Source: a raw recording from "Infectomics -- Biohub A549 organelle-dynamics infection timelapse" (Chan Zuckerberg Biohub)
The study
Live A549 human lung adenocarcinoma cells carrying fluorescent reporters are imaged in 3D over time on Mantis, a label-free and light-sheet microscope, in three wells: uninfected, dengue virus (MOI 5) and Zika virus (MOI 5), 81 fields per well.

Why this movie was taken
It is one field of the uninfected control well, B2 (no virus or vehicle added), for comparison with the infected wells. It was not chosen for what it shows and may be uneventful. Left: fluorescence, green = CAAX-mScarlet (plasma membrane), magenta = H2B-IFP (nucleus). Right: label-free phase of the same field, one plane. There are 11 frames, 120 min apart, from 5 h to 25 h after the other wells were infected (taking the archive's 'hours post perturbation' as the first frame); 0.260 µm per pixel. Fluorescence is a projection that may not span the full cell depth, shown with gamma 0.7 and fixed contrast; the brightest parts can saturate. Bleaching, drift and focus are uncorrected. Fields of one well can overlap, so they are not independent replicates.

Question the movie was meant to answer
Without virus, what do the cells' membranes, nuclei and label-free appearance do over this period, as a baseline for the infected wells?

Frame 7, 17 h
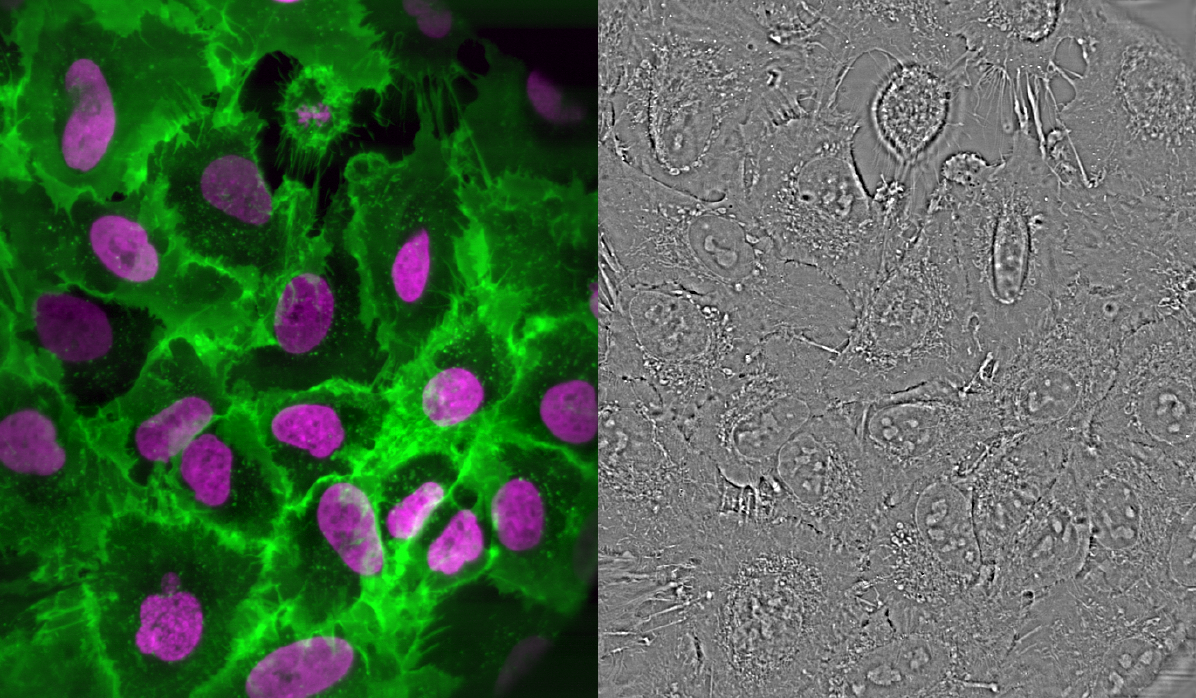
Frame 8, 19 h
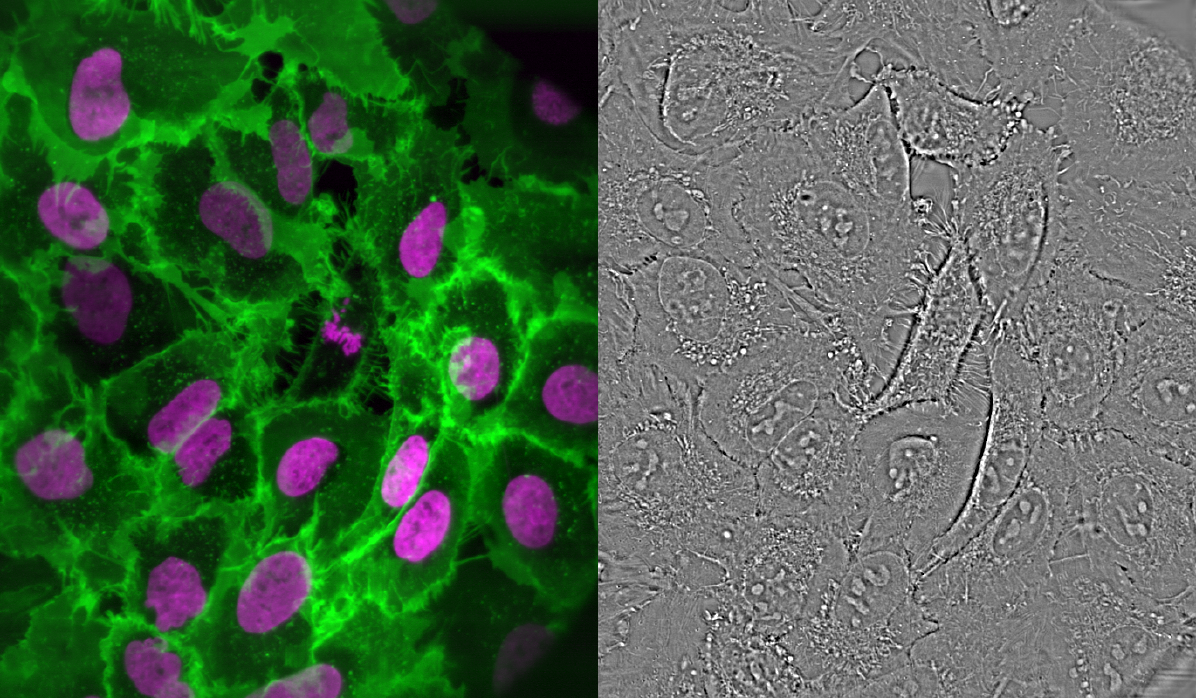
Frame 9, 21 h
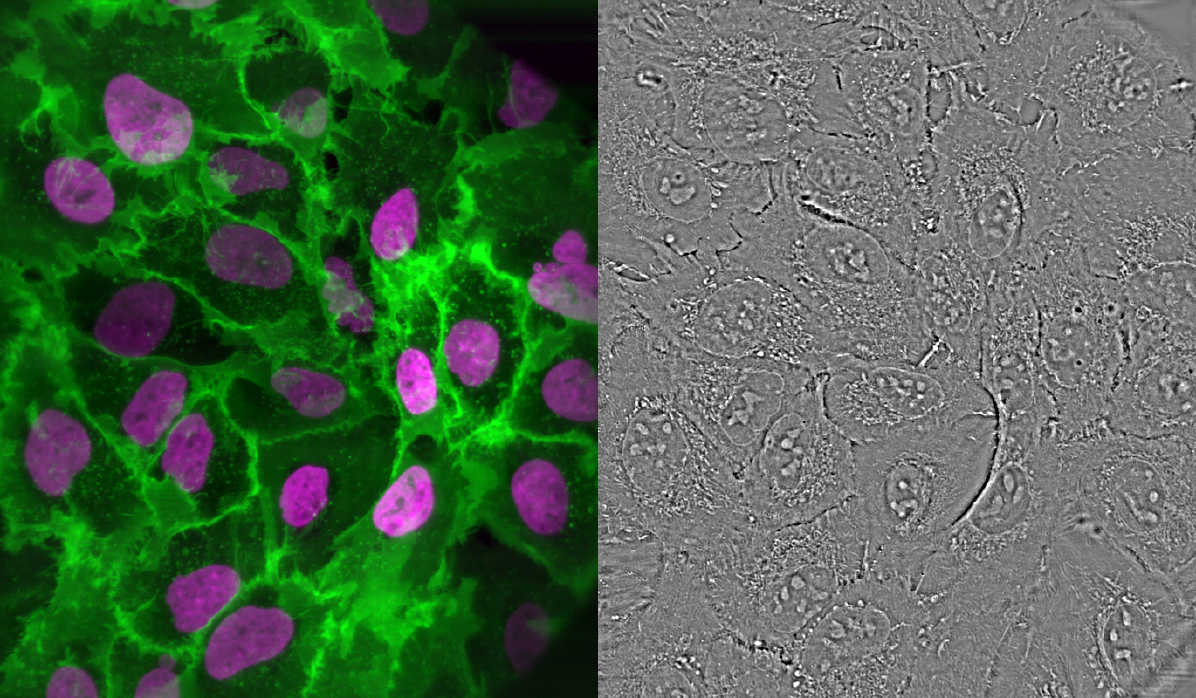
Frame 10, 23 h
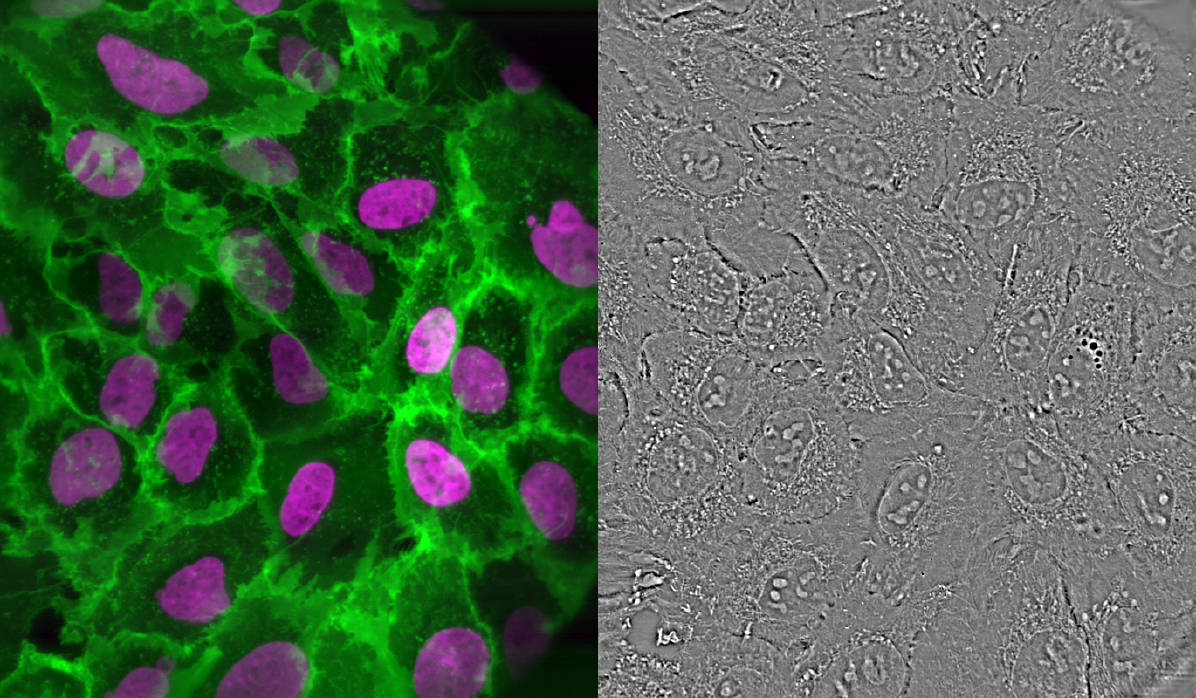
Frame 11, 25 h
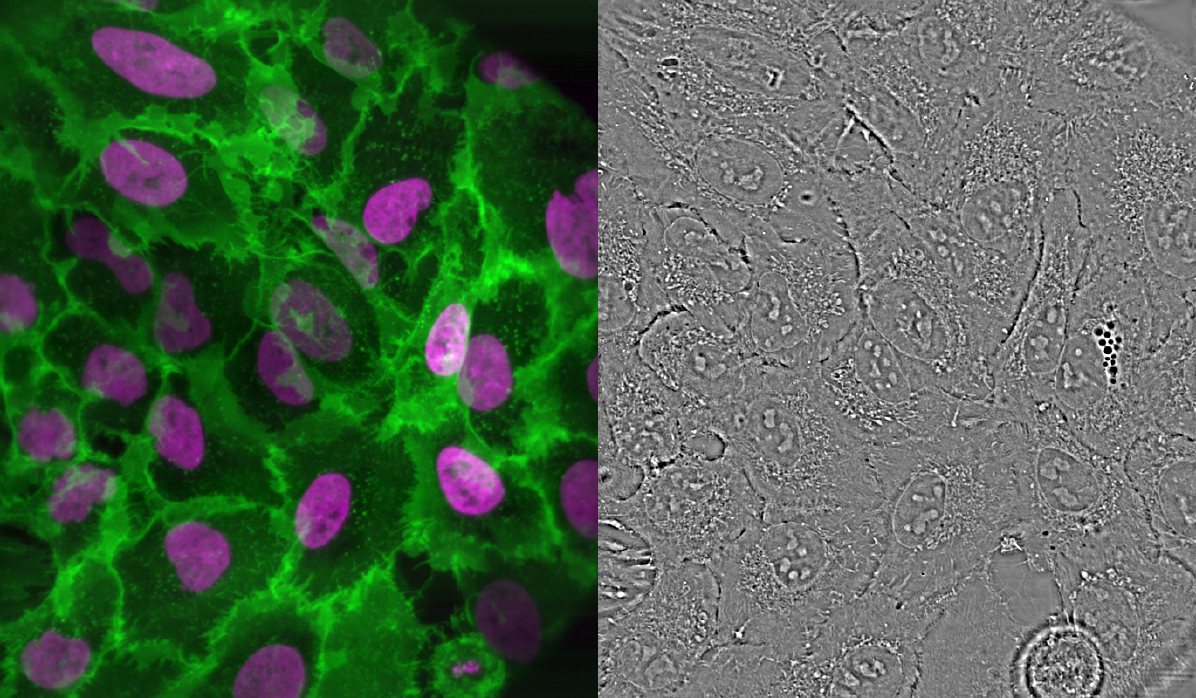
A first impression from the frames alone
One uninfected cell builds a persistent, growing cluster of vacuoles. Seen: a few phase-dark round bodies at 21 h become about six at 23 h and a chain of about twelve at 25 h, each 1-2 µm, next to an otherwise ordinary interphase nucleus. Other cells in the field show no comparable cluster. Inference: macropinosomes, swollen endolysosomes or another fluid-filled compartment; lipid droplets are less likely from the phase contrast sign but are not excluded. It matters because Zika can induce vacuoles in other cell types, so this control cell is a potential false positive for infection.

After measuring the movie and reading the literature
One uninfected cell gathers small vacuole-like bodies
In a virus-free control, one lung cancer cell out of roughly 85 visible at the end gained about fourteen 1–2 µm bodies beside its nucleus within a few hours; they look like fluid-filled vacuoles, but what they are was not tested.

What was not tested comes first. There is no z-stack, fluid tracer, lysosome marker or lipid dye here, so the identity and cause of these bodies are unknown. The one membrane test available, overlap of the bodies with CAAX-labelled membrane, was positive in only 1 of 4 tests (23 h yes; 21 h, 25 h and the dengue cell no).

What is seen is solid but small. In an increasingly crowded uninfected A549 sheet, one cell gathers sharp round dark bodies against an ordinary interphase nucleus: seven at 23 h, fourteen at 25 h, about 1–2 µm across. It is 1 of 23 segmented nuclei in this field and 1 of about 85 in four control fields. Elsewhere in those fields, boxes of similar size held at most 7 at 23–25 h, so the 25 h cluster stands well outside background and the 23 h one barely does. Area rises from 23 to 25 h at all five thresholds; the count barely rises at the loosest.

The reported 21 h start is weaker than described. One of those bodies is a fixed spot present in every frame and all six movies, leaving about three weak candidates.

The display did not create the cluster: it moves with the cell and is absent at those pixels elsewhere. But showing a single phase plane could produce part of the apparent growth if existing bodies moved into it, and clipping with high-pass filtering sharpens their darkness and bright rims. The fluorescence projection may miss their membrane.

Dense structures such as nucleoli are bright here, and in the dengue field similar-sized droplets are bright while another cell's vacuoles are dark. Low-density, fluid-filled vacuoles are therefore the best inference. Lipid or lamellar bodies with inverted contrast remain the main rival, and PMC11496782 shows that contrast sign can mislead.

One of three other control fields has a brief group of four to five bodies in one cell; none has a large cluster. The dengue field has one far more vacuolated cell, the Zika field none in a spread cell. No infection reporter exists, so no rate comparison is made. The practical point is one counter-example: similar dark bodies can occur in the control well.

The record has no paper and does not mention vacuoles. The nearest paper opened, PMC9267113, shows drug-induced macropinocytic vacuoles in A549 within four hours. What remains new is one untreated cell. The archive's z-stack, a blind count over 81 control fields, and dextran, LAMP1 and lipid dyes would decide.

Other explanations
1) Lipid droplets or A549 lamellar bodies with inverted contrast (about 0.17). For: one plane; dense spheres can look dark when defocused or strongly scattering; PMC11496782 reports both endocytic vesicles and lipid droplets as bright in its phase contrast, so sign alone can mislead. Against: uniform darkness over sizes with nucleoli in focus; bright droplets of similar size in the dengue field.
2) Bodies already present that moved into the phase plane (about 0.2 for part of the rise; compatible with the vacuole reading). Not testable without the stack; area rises at every threshold, but one plane cannot separate the two.
3) Early methuosis, paraptosis or another dying state (about 0.1, overlapping). Against: ordinary nucleus and spread cell; the movie ends at 25 h.
4) Debris on or under the cell (about 0.03). Against: round, packed by the nucleus and moving with the cell; debris elsewhere is irregular and of mixed contrast.
5) Fixed artefact (about 0.02 for the cluster; true of one 21 h body). Against: the cluster is absent at those pixels in other frames and movies.
6) Stray infection of the control well (<0.02). No evidence; no channel could show it.

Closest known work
Nearest: PMC9267113 (opened). A549 cells show phase-visible vacuoles 4 h after Jaspine B, filled by Lucifer yellow and inhibited by EIPA. Same line and similar time scale; differs in being drug-induced and tracer-tested. What is left as new is only that one untreated, uninfected A549 cell shows similar-looking bodies in label-free phase.
PMC4329815 (opened in passages): review; constitutive macropinocytosis can be more active in cancer cells than commonly appreciated, and its perturbation gives phase-lucent vacuoles. Not A549 controls.
PMC11581322 (opened in passages): BK polyomavirus induces transient endo-/lysosomal vacuoles, with mock controls and dextran. Different virus and cell type.
PMC11496782 (opened in passages): phase-contrast appearance of endocytic vesicles, lysosomes and lipid droplets in Vero cells, with Japanese encephalitis virus time-lapse.
PMC6249643 (opened in passages): holotomography of infected and uninfected HeLa cells; passages read do not discuss vacuoles.
PMC9555206 and PMC7697661 (not opened, abstracts): Zika-associated vacuoles in neural progenitors.
PMC10803372 (not opened, abstract): vacuolation on PIKfyve inhibition.

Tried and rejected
Loose detector: many small false clusters at cell edges, ruffles and debris. Replaced by dust-masked clustering, which recovers this cell and the visible dengue cell (10 bodies, an undercount of merged vacuoles) and no cluster above 4 elsewhere; it can miss small groups.
CAAX-membrane test: positive in 1 of 4 tests, rejected as evidence for an endocytic origin.
Spot at x512 y308 as a vacuole: rejected, fixed artefact.
Count as the measure of growth: depends on threshold (11→13 at the loosest, 4→12 at the strictest); area is steadier.
Frequency in control against infected wells: not attempted; one field per virus and no infection reporter.
Whole-frame focus index: no jump (13.5, 14.0, 14.4), but it also follows cell crowding and cannot rule out local plane changes.

